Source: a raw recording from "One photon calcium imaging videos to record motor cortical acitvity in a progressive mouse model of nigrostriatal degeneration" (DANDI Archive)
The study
The authors image excitatory neurons of primary motor cortex (M1) repeatedly, at several ages, in control mice and in MitoPark mice, which gradually lose nigrostriatal dopamine neurons. They ask how cortical activity and skilled movement change as striatal dopamine declines.

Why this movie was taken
It is one of many sessions in that longitudinal collection, not chosen for what it shows. MitoPark mouse ncb2769, 18-week age point, moves freely in a reach-to-grasp session; no reach times are given. Viral CaMKII-GCaMP6f brightens as calcium rises when a neuron fires. Cells are listed as layer 5 corticospinal neurons, seen from the side through a prism lens with a head-mounted one-photon microscope. Left: fluorescence with out-of-focus glow; any blood vessels look dark. Right: same field, local dF/F minus its 25 px blur (removing field-wide changes), zeroed at each pixel's 25th percentile, -0.5% (black) to +6.6% (white); vessel edges can also show with motion or width changes. Recorded at 20 Hz, 7 raw frames averaged per frame (0.35 s), so fast events are smoothed; about 60 s excerpt from a longer session. No motion or bleaching correction. Scale not recorded; picture may be rotated or mirrored.

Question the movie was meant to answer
Which M1 neurons are active during the session, when, and how does their activity compare across ages and with controls?

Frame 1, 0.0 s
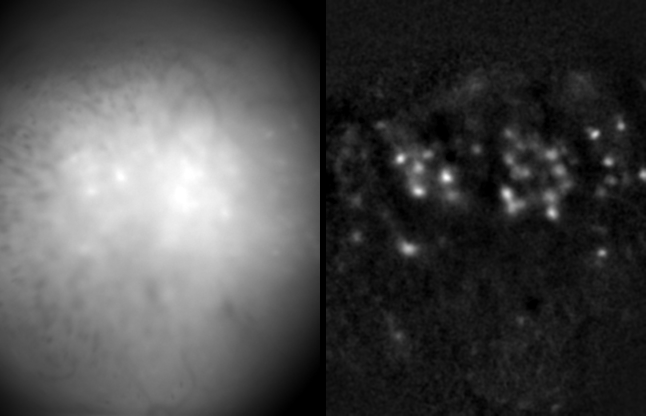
Layer 5 corticospinal neurons of motor cortex are the output cells being filmed: their axons run to the spinal cord, where they shape forelimb movements such as a reach. Each spike opens voltage-gated calcium channels, and GCaMP6f brightens as it binds the calcium that enters, then dims over hundreds of milliseconds as pumps clear it. A spot therefore reports recent firing, not single spikes. Midbrain dopamine neurons influence these cells mainly through striatum, basal ganglia and thalamus, and more sparsely by direct projections to M1. In MitoPark mice that supply fails gradually because the dopamine neurons lose mitochondrial function; at 18 weeks the loss is probably well under way, though nothing here measures it.

The excerpt opens with the population already active. Some two to three dozen soma-sized spots sit above their own quiet level, the strongest in a group to one side, a central ring-like cluster and a scattered set beyond it. Most lie in one band across the field, as expected if the prism cuts across a cell layer, while tissue on either side is nearly silent. Such co-activity could accompany movement, but without reach times that is a guess. Overlapping out-of-focus cells may merge within the cluster.

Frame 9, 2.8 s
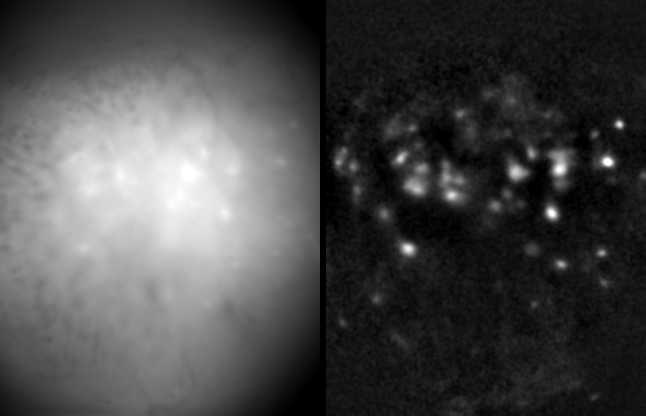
The corticospinal population stays active, but firing passes from some cells to others, so this is turnover rather than one shared burst fading. In the side group, two neurons brighten to peaks between about 0.7 and 1.4 s and then dim, while a close neighbour of one brightens as that cell fades. The central ring breaks up: its lower cells on the side facing that group decline, while an inner cell and several along its far side strengthen. The ring was therefore a chance set of co-active cells, not a fixed unit. One outlying neuron rises sharply only after 1.7 s, and another dips near 1.0 s and recovers, consistent with renewed firing.

Vessels stay in place, so a field shift does not explain this. Changing thalamic and recurrent excitation, shaped by local inhibition, probably selects successive subsets. In other mice, corticospinal cells are active in sequence during successful precise forelimb pulls (PMC10175564); here the behaviour is unknown. Dimming lags the end of firing because calcium must be cleared and GCaMP6f must release it.

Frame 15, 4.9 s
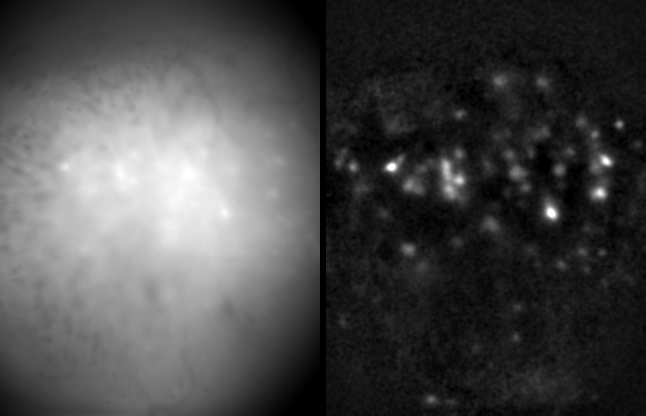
Firing in the corticospinal population is still being handed on, and individual neurons now separate by how long they stay active. The strong cells left in the former ring lose calcium at different rates: those on its far side halve by about 4.2 s, while the inner one holds until then. An outlying neuron below the side group fades smoothly, halving over about 2 s, slower than GCaMP6f usually decays after an isolated spike in other work, so either its firing tapered off or a large calcium load was cleared slowly. One scattered neuron instead stays bright throughout, which requires repeated spiking to keep replacing the calcium that its pumps remove.

Others are recruited in turn. Within the side group, an inner cell climbs to a peak near 3.8 s and dims as its close neighbours brighten, while the cell at the group's outer edge ramps up from 3.8 s to its strongest at 4.9 s. A nearly silent neuron at the opposite end of the band appears by 3.8 s and keeps rising. Such ramps probably reflect spikes accumulating under sustained input. Because gains and losses overlap across the band, a common arousal or movement burst alone explains them poorly.

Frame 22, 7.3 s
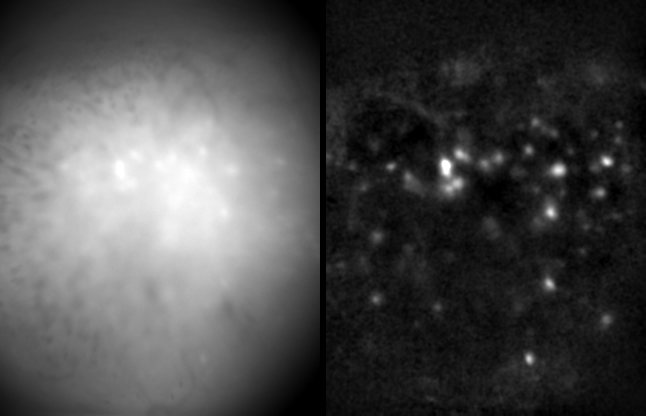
Firing now spreads beyond the band, into tissue that was nearly silent. Several isolated neurons below it come on at different times: one is visible by 6.3 s and strengthens to 7.3 s, while another emerges at 6.6 s and grows brighter. The opening note was therefore too quick to read the band as the boundary of a cell layer; these neurons were there but quiet. Meanwhile two hazy cells on the band's opposite side, brightest near 5 s, fade to roughly half by 6.3 s. The fixed vessels keep their position and contrast, so the staggered onsets are real recruitment rather than a change of focus.

In the side group, the outer cell's calcium decays steadily after 5.6 s, as an inner neuron surges by 5.2 s and stays high, so it probably keeps spiking. A neuron in the scattered set jumps between 5.6 and 6.3 s and holds, whereas one nearer the far end of the band peaks near 5.6 s and declines. Probably each cell weighs its own mix of excitation and inhibition, making firing durations differ even among neighbours.

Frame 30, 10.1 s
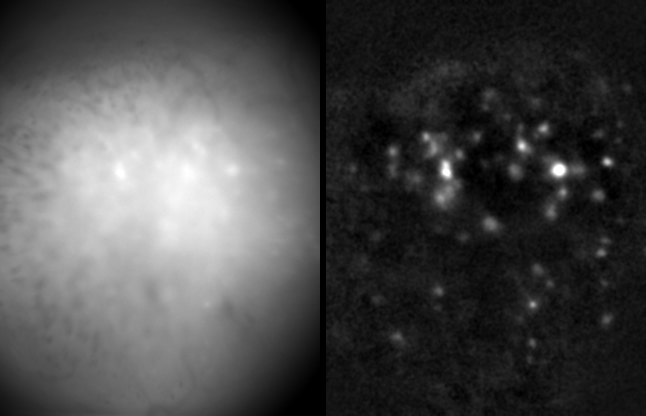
The corticospinal population is now dominated by a few sustained cells while a changing cast turns over around them. One scattered neuron climbs almost without pause from 7.7 s to its brightest at 10.1 s, visible even through the raw glow, so calcium entry keeps outrunning its clearance, probably through repeated spiking. The bright inner side-group neuron holds until about 9.1 s and then loses calcium, while a touching cell just below it brightens; by 10.1 s the two are equal. Two neurons are therefore exchanging places where one seemed to persist. Other cells above them in the side group come on from 8.8 s.

Between the side group and the scattered neuron, a small knot of neurons switches on by 8.4 s. They begin nearly together but soon diverge: by 9.8 s two have strengthened while others fade. Shared excitation probably started them, with local inhibition or differing inputs shaping what followed, although scattered light could exaggerate their synchrony. Two further neurons nearby are clear only by 9.8 s.

Below the band, the two strongest isolated cells fade, mostly by 8.7 s, and different neurons appear by 9.8 s. Vessels and long-lasting cells hold position, so this is not sideways motion.

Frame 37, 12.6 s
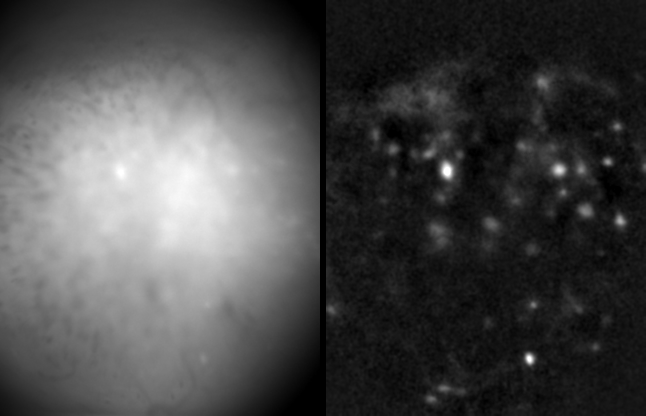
The corticospinal population sheds nearly half of its active cells by about 11.5 s and regains some by 12.6 s, with strong firing held by fewer neurons. The scattered neuron that dominated at 10.1 s declines gradually after about 10.5 s, so its spiking probably tapers rather than stops. In the inner side-group pair, the lower cell completes its takeover: it strengthens from 11.2 to 11.9 s and stays bright while its upper partner, briefly revived near 12.2 s, is now the weaker. Cells above and below the pair fade. These opposite changes point to cell-specific drive, perhaps with local inhibition, rather than one shared input ending. The small knot has largely faded.

Most isolated cells below the band are dim by 11.2 s, but one far below that had fired near 7.3 s comes on again by 11.9 s and brightens sharply, as expected from a fresh spike burst. Two neurons beyond the scattered set also emerge by 12.2 s.

Diffuse signal above the band may come from active neurites or out-of-focus cells. Near the tissue's lower edge, two or three small spots light up one after another and together look like a curved streak; they could be separate somata or patches of one neurite.

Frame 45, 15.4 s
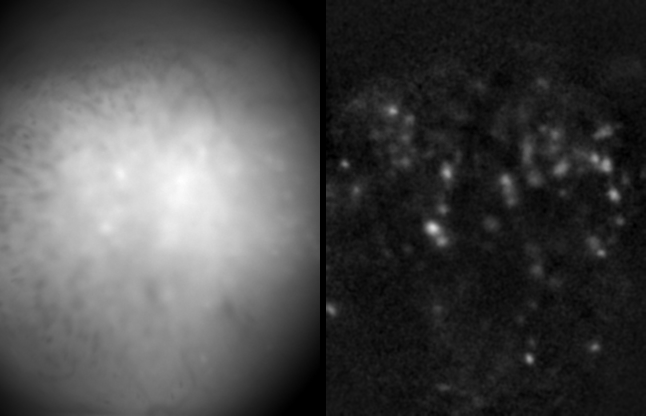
The corticospinal population now hands its strongest firing from one side-group neuron to a pair just below it. The lower inner neuron holds until about 13.6 s, then dims steadily, so its spiking is probably tapering. The two cells below were faint at 12.6 s and climb together to near equal brightness by 14.0 s, but only the upper one keeps strengthening to 15.4 s. As in the earlier knot, shared excitation may have started them before their inputs or local inhibition diverged.

Between the side group and the scattered set, one neuron peaks weakly near 14.0-14.3 s, and its immediate neighbour then rises as it fades. Overall activity falls through 14.7 s, and the diffuse signal above the side group disappears. Around 15.0-15.4 s several cells then come on at both ends of the band. This only partly restores the number active near 13 s, so it is replacement of fading cells more than a new network-wide state.

The far-lower neuron peaks near 12.9 s and fades gradually, as calcium clearance would produce, and the spots at the tissue's lower edge fade on their own schedule.

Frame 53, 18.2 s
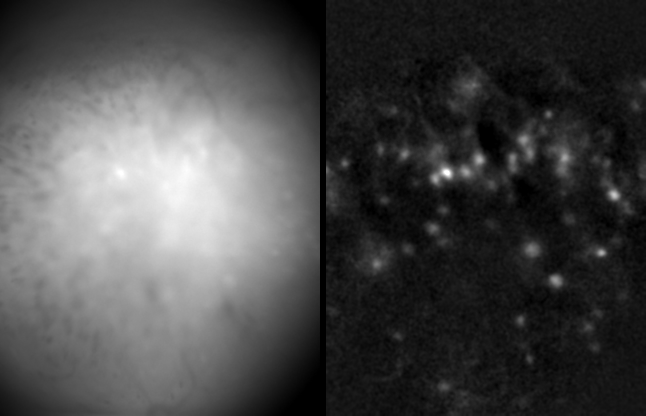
The corticospinal population concentrates its firing along the middle of the band, and the lower inner side-group neuron, which had been tapering, fires hard again. It brightens from about 16.4 s to a peak near 17.8-18.2 s without moving, so fresh spikes are reloading its calcium, while the pair below fades gradually. A close neighbour joins by 16.8 s, then by 17.8 s several cells bridging toward the former ring come on together. Activity spreads quickly at the end: the active area grows by about a third between 17.8 and 18.2 s, probably through shared excitation.

The cells that had come on at the side-group end near 15.0 s mostly dim by 16.4 s, though one of them fires again at 16.8 s. Below the band, neurons still take separate turns: one peaks near 17.1 s, another holds from 16.8 s, and a third emerges by 17.8 s.

Diffuse signal returns above the band, probably from neurites or out-of-focus cells. The dark patch beside it comes from subtracting the rising light of its bright surroundings; its own raw signal does not fall, so it does not show that neurons were inhibited.

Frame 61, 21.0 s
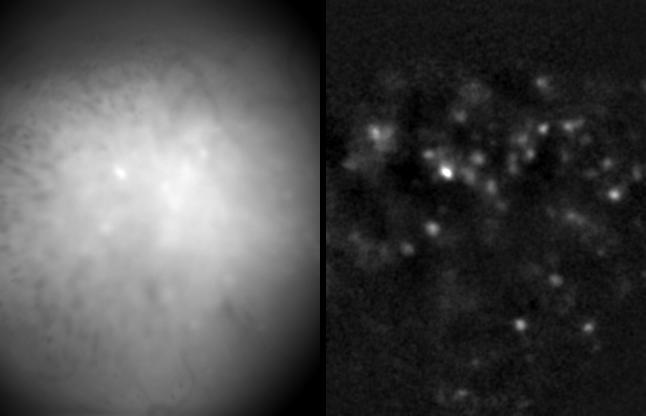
The lower inner side-group neuron keeps firing hard while a wide bout of activity crests at 18.9 s, the broadest since the opening seconds, and then passes along the former ring's chain of cells. The cells bridging toward the ring, and those on its near side, peak together around 18.5-18.9 s. One bridging cell is mostly dim by 19.6 s, while the strongest ring cell holds to about 19.2 s and then fades. A neuron at the chain's outer end is clear only by 19.2 s and peaks near 19.6-19.9 s, when others just beyond it also brighten. Recurrent excitation could pass activity along this way, but staggered outside inputs would look the same. The inner neuron's calcium stays high as its partners lose theirs, so its drive is at least partly its own.

Below the band, one neuron vanishes by 19.2 s and a cell at nearly the same place is bright by 21.0 s, probably the same neuron firing again. At the side-group end, a hazy cluster emerges by 20.6 s, perhaps overlapping out-of-focus cells.

The dark patch fades as neighbouring signals weaken, as expected if it was produced by background subtraction.

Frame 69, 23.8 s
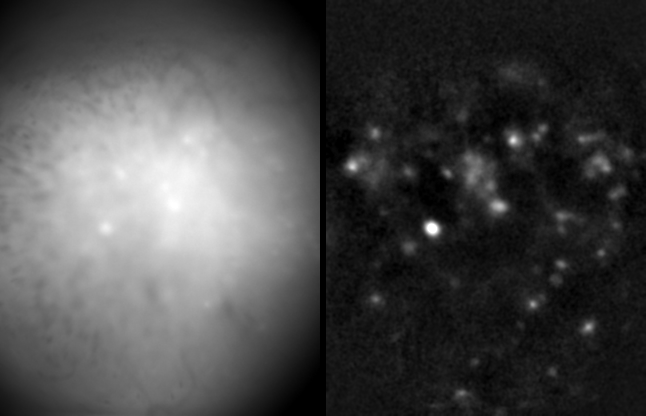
The corticospinal population passes its strongest firing from the lower inner side-group neuron to a cell below it, and the two overlap as they exchange. The inner neuron's calcium falls steadily from 21.3 s to little more than a third by 23.4 s, so its long spell of spiking is probably tapering off. The cell below starts to climb near 20.6 s, before that fall begins, and keeps rising to 23.8 s, which implies repeated spiking. Because the rise comes first and the cells are several cell-widths apart, separate inputs explain the exchange at least as well as inhibition between them.

Another neuron, on the upper side of the former ring nearest the side group, emerges by 22.0 s, peaks near 23 s and then dims slowly. Its faint arms could be active proximal dendrites or blurred neighbours. By 23.4 s a hazy knot of bridging cells fires together, and a distinct neuron at its lower edge strengthens to 23.8 s, joined by a cluster at the far end.

Below the band, one neuron falls silent while another nearby holds its calcium, so these cells are still driven individually.

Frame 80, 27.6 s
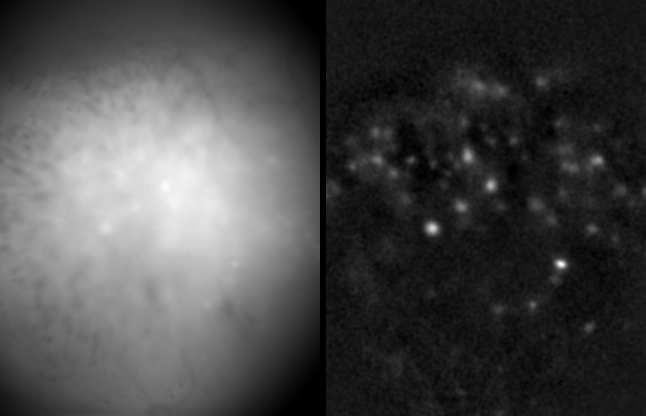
The corticospinal population loses its strongest shared firing and breaks into smaller, separately timed bouts. The neuron below the side group reaches its calcium peak near 24 s and then declines, to about half by 27.6 s, so its spiking is probably tapering rather than stopping.

The hazy knot of bridging cells comes apart. Its lower-edge neuron fades from 24.5 s and the haze thins by 25.9 s, while one cell within it stands out by then and stays bright, and another, at its upper end, dims and brightens again by 27.6 s. The haze was probably neurites or out-of-focus cells mixed with these somata, so the knot's apparent synchrony may have been overstated.

Elsewhere, a neuron above the band peaks near 25.2 s, and a side-group cell and one at the far end peak near 25.9-26.2 s. Below the band, most cells fade, but one long-faint neuron surges after 26.2 s and shows even in the raw signal, as fresh repeated spiking would produce. Its neighbours do not follow, arguing against refocusing.

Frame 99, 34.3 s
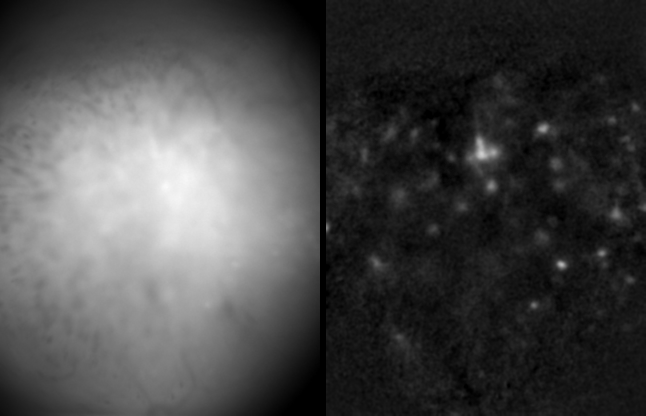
The corticospinal population passes through a deep lull, quietest near 31.5 s, recruits a modestly wider set of cells by 32.2 s, then fires strongly at fewer sites. The neuron below the side group loses most of its calcium by 30.8 s, completing its decline, while a nearby cell peaks near 30.4 s as it fades. The persistent bridging cell dims after 28.7 s but stays active. The lone neuron below the band falls to about a third of its peak by 31.1 s, then rises again to a second peak near 32.9 s at the same spot, so it works in separate bouts.

The cells lit by 32.2 s partly encircle a dark patch, which may be background subtraction rather than inhibition.

By 34.3 s a branched signal appears where one bright cell had been, with a thin upward process. Probably a strong spike burst has carried calcium signals into proximal and apical dendrites, though overlapping neurons could mimic this. A faint streak also appears far below, while the fixed vessels keep their sharpness, so a change of focus is unlikely to have revealed either signal.

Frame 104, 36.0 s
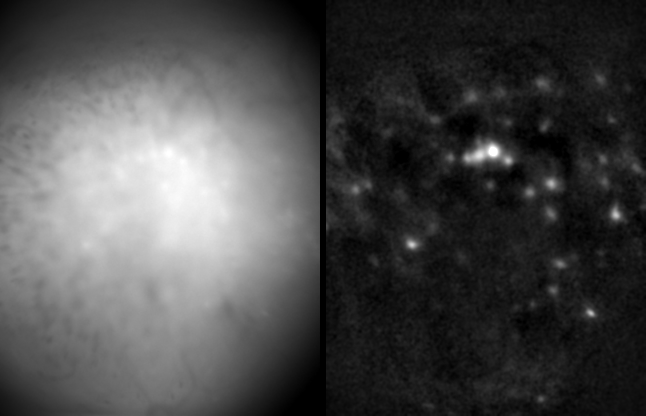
The corticospinal population now concentrates its strongest firing in a row of adjacent neurons, with smaller hand-offs continuing elsewhere. The branched signal resolves into separate somata: the cell on one flank rounds up by 35.0 s and holds at the display limit from 35.3 s, bright even in the raw glow, so it is probably spiking repeatedly. Cells on the other flank brighten until about 35.7 s, and a smaller neighbour joins at the row's end. The sideways arms I read as proximal dendrites were therefore mostly neighbouring cells. The upward process fades as the brightest soma rises, so it more likely belongs to the middle cell, perhaps as its apical dendrite. The raw glow of the whole field also rises by nearly 3% to 36.0 s; shared activity, blood volume or illumination could cause this.

Below the band, one neuron fades after 34.6 s while a nearby one climbs to its brightest at 35.7-36.0 s. Three cells below the row come on by 36.0 s, probably through shared excitation, and a neuron far below brightens steadily from 35.3 s. The far-lower streak is gone by 35.0 s with no change in vessel sharpness, so it was a brief local signal of uncertain origin.

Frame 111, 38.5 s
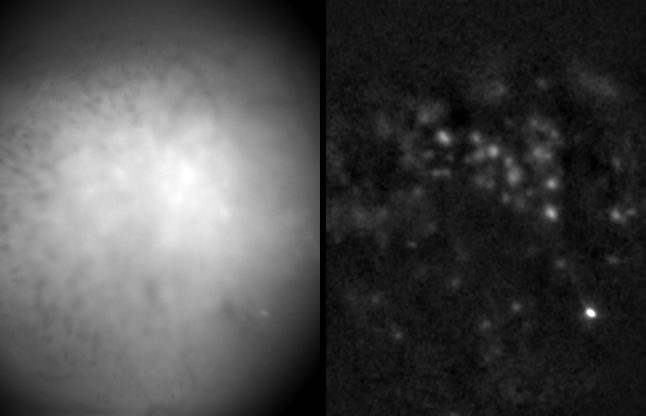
The corticospinal population replaces its concentrated firing with weaker activity spread over many neighbouring cells, while one neuron far below the band fires ever harder. The brightest row cell stays near the display limit until about 36.7 s, then loses calcium over the next 1.5 s, so its spiking is probably tapering. Its small end neighbour peaks around 36.4 s and dims.

Below the row, one cell appears at 37.1 s and a hazy knot joins it by 37.8 s. The knot's signal then shifts to cells nearer the row by 38.5 s, but cells on both flanks are brighter by then. Shared or recurrent excitation could recruit them in this order. The row's dark surround lifts as it fades, supporting background subtraction, so some weak cells may be unmasked rather than newly active.

The far-lower neuron climbs steadily to the display limit and shows in the raw signal, implying repeated spiking. By 38.5 s a thin process runs from it toward the band, probably its apical dendrite carrying a calcium signal.

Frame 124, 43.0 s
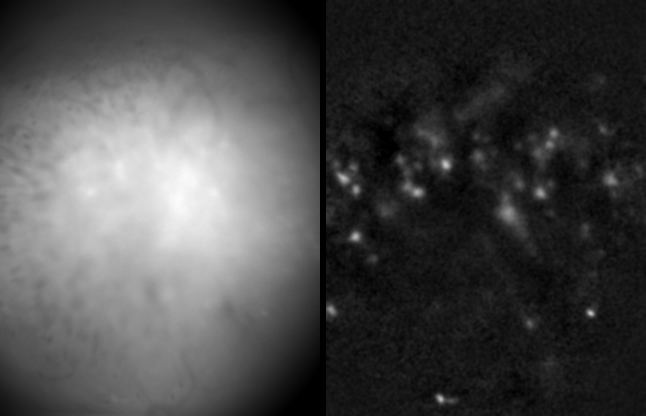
The corticospinal population first fires hard in two scattered neurons, which brighten by 38.8-39.2 s and largely fade by 40.6 s, then moves its strongest band firing toward one end. There, a neuron barely above quiet at 38.5 s climbs to a peak near 40.9 s, then loses calcium as a cell on its inner side brightens. Neurons at the band's extreme end join from 41.6 s and form a bright cluster by 43.0 s, probably under shared excitation. The far-lower neuron's calcium peaks near 39.5 s and then falls, to less than half by 43.0 s, so its spiking is probably tapering. Its thin process stays visible until that peak and is lost by 39.9 s, which fits a dendrite sharing the soma's calcium signal.

A longer oblique signal builds from 39.9 s below the band's middle, breaks into patches, then becomes a bright patch with a tapering tail by 43.0 s. Dendrites or a string of blurred cells could produce it. At the tissue's lower margin, another neuron appears by 41.3 s and strengthens, with a short process beside it.

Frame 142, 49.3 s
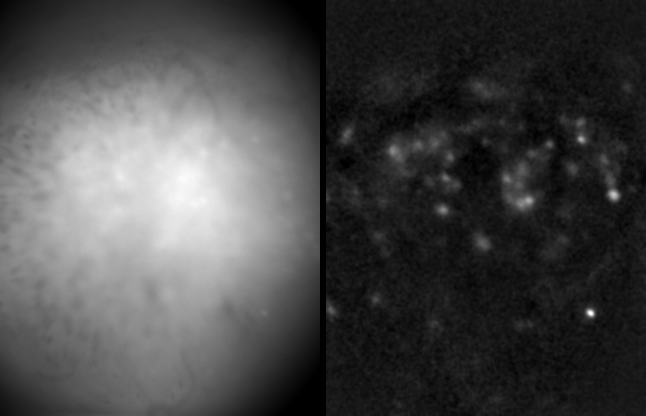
The corticospinal population builds a wide bout over about a second, crests at 45.1-45.5 s, then returns to separately timed cells. One upper-edge neuron ramps from 43.4 s and its neighbours from about 44 s, while others, including one of the pair across a gap, jump from quiet only between 44.1 and 45.1 s; the middle cell and the chain below it also brighten. The active area doubles as the extreme-end cluster fades. This staggered recruitment suggests shared excitation reaching cells that differ in their inputs, perhaps movement-related. They do not switch off together: the brightest upper-edge cells lose much of their calcium by 46.2-47.2 s, while the pair across the gap persists longer.

The same far-lower neuron that peaked near 39.5 s fires a second bout: its calcium jumps from 44.8 s to a new peak near 47.2 s, then falls by about 40% by 49.3 s. Its thin process lights up again around that peak, strengthening the reading of its dendrite. A blurred cell below the band peaks near 48.3 s, when a neuron at the band's flank also peaks.

The oblique patch gives way to a compact cell, then by 49.3 s to a curved chain with two bright somata at its base. This favours several neighbouring neurons over one dendrite, although a tail at 46.2 s leaves neurites possible.

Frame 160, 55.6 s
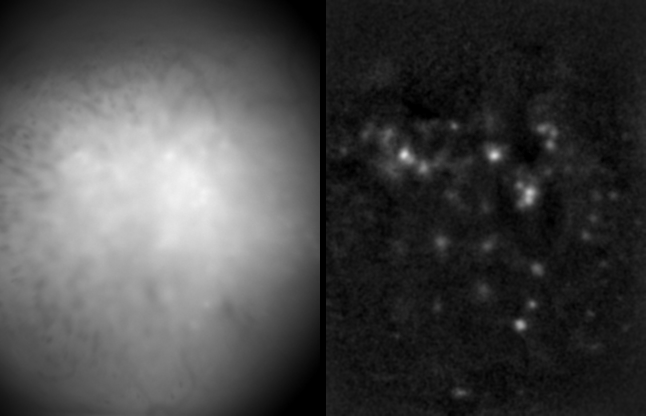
The corticospinal population narrows its firing to a compact knot of neurons, passes through a lull, its quietest moment since about 31.5 s, then recruits cells across the field again. The curved chain's upper soma surges to a peak near 51.4 s, while the flanking cell at its base becomes the brighter by 52.5 s and peaks near 53.2 s. Their separate time courses strengthen the reading of neighbouring neurons rather than one dendrite. The knot dims by 54.6 s, but a cell beside the former peak then brightens, so local firing is redistributed rather than ended.

The far-lower isolated neuron keeps losing calcium and is nearly silent by 54.6 s; the flank neuron peaks near 50.4 s and also fades.

By 55.6 s, side-group cells, a middle neuron already rising at 54.6 s, and several cells below the band are bright. One of those below had fired near 50 s, so it probably fires in separate bouts. This moderate, scattered recruitment suggests renewed shared excitation, perhaps movement-related, although the middle cell's earlier start shows it was not fully synchronous.

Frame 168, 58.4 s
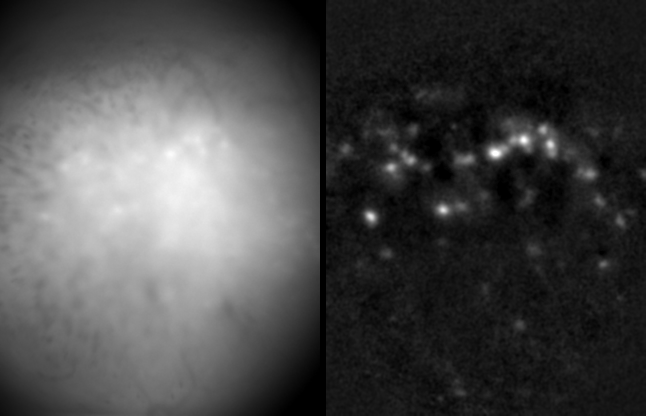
The corticospinal population sustains the recruitment that began by 55.6 s but moves its strongest firing along the band. A chain of side-group neurons strengthens from 56.7 s, peaks near 57.0-57.4 s and then dims. A cell beside the middle neuron follows a similar course. The middle neuron stays active and brightens further by 58.1 s, when cells beyond it switch on and link it to an already active cluster, forming an arc that is strongest at 58.4 s. Recurrent excitation could help pass activity along, but the cells already firing ahead of it argue against a simple travelling wave; staggered inputs fit equally well.

Below the side group, an isolated neuron surges from near quiet at 56.0 s to the display limit by 57.0 s, as a strong spike burst would produce, and another near it climbs only after 57.4 s. The compact knot and deeper cells meanwhile lose calcium gradually, so firing is redistributed rather than uniformly increased. Dark patches inside the arc probably reflect background subtraction. Without reach times, movement remains only a possible cause.

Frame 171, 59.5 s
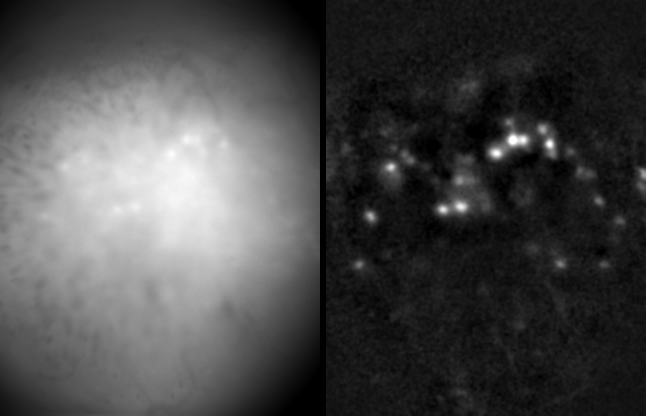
The corticospinal population widens its activity again, to its broadest since about 19 s, while holding its strongest firing in the arc. The middle neuron stays bright. Just beyond it, the weaker of two touching cells climbs from 58.4 s to the arc's brightest by 59.5 s while its neighbour holds nearly steady, so this is addition rather than exchange. A small neuron above them resolves from haze by 59.1 s, and cells farther along fade. Below the arc, between it and the side group, one cell of another pair rises until it about matches its partner, which only begins to dim in the last frame. Hazy signal with a soma-like spot grows above that pair, probably out-of-focus cells or neurites joining in. In the side group the earlier chain fades, but a cell at its outer edge switches on after 58.1 s.

Single neurons also come on at the far end of the band and on both sides below it, as others decline. Touching cells joining in at slightly different times suggest shared local drive with cell-specific timing. The raw glow of the whole field rises about 1% as this happens; shared activity, blood volume or illumination could cause that. The excerpt therefore ends with recruitment still high; it cannot show whether this relates to reaching or to dopamine loss.

